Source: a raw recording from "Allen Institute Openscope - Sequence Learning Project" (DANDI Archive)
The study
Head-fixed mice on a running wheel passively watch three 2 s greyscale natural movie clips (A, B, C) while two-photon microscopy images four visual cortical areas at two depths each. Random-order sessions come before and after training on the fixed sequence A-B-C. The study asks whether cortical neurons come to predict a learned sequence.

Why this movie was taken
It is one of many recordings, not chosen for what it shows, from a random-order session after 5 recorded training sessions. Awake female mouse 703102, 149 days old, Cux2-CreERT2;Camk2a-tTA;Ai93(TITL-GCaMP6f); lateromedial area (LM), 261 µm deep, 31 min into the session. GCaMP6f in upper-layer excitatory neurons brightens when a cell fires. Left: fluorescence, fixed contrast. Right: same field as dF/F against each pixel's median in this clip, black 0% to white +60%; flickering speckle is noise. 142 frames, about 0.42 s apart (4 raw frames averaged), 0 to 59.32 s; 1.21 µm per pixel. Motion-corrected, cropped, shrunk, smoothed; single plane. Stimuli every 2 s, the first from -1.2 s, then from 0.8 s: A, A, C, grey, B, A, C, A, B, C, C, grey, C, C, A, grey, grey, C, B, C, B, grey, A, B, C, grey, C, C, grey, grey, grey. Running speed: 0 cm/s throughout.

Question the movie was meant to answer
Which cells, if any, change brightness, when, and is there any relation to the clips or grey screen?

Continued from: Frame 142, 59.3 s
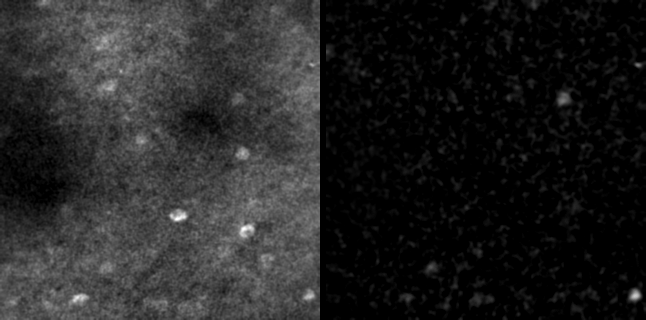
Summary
Excitatory upper-layer neurons in LM integrate visual and recurrent input, while inhibition probably keeps their firing sparse. Spikes admit calcium, GCaMP6f brightens, and pumping out the calcium dims it again.

The field was near baseline at 0.0 s, then scattered neurons fired in turn, usually for one to a few frames. Lower-field cells and neuropil rose together at 0.8 s. One upper-right cell fired repeatedly from about 12 to 16 s. Strong bursts at 17.2 s (lower-left) and 18.1 s (central-lower) also lit dendrites, as expected from spikes travelling back into branches. An upper-left group fired at 26.9 s with an 8% neuropil rise, and other cells followed by 27.3 s. Firing continued through grey, notably at 22.3, 32, 42, 50 and 56 s, between near-silent moments at 40.8, 45.0 and 54.3 s.

Steadily bright cells and background texture kept their appearance during the sudden changes, so these are better read as firing and calcium clearance than as tissue movement.

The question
Partly answered. The movie clearly shows which cells change: dozens of scattered neurons, most only once or twice.

There is a weak relation to the stimuli, but no cell responds every time. A lower-right cell rose 0.9–1.0 s into four of eleven Cs, a neighbour about 1.4 s into two, and the central-lower cell burst at 1.3–1.4 s in two and rose weakly in two more. Lower-right neuropil averaged about 1% above its median there, against 1% below in mid A and in grey; shifting the trace in time rarely matched this C peak (p = 0.007). Several of the strongest cell–stimulus matches also beat all 141 time shifts, although they were picked after the fact.

In two other LM recordings from this mouse, neuropil dims through A and brightens in mid B; those profiles resemble this movie's only moderately (r = 0.6–0.7, p about 0.04). Learned prediction is unsupported: A-then-B-then-C gave strong bursts at 17.2–18.1 s but none comparable by 48.0 s.

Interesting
1. All five bursts of the top-edge neuron began in grey, four of them 1.2–1.5 s after a clip ended, and the lower-right-edge cell fired only in grey. Confidence is low: a time-shift test was not significant (p = 0.18 and 0.07), and a day earlier the top-edge cell burst once in grey and once in A, missing other greys. Test: vary clip and grey durations over many repeats.

2. Lower-field cells and neuropil share a moment about 1 s into C. They may share a receptive-field region crossed by the same feature. Confidence is moderate for the neuropil, low for single cells; with only three full Cs, the day-earlier movie did not reproduce it. Test: map receptive fields, then repeat C alone and spatially masked.

3. Upper-left neighbours brightened together with surrounding neuropil at 26.9 s; one of them paired with a different left-edge cell at 40.0 s. They may share local input in changing combinations. Confidence is low to moderate. Test: fast volumetric imaging in each clip and in grey, and stimulation of single cells.

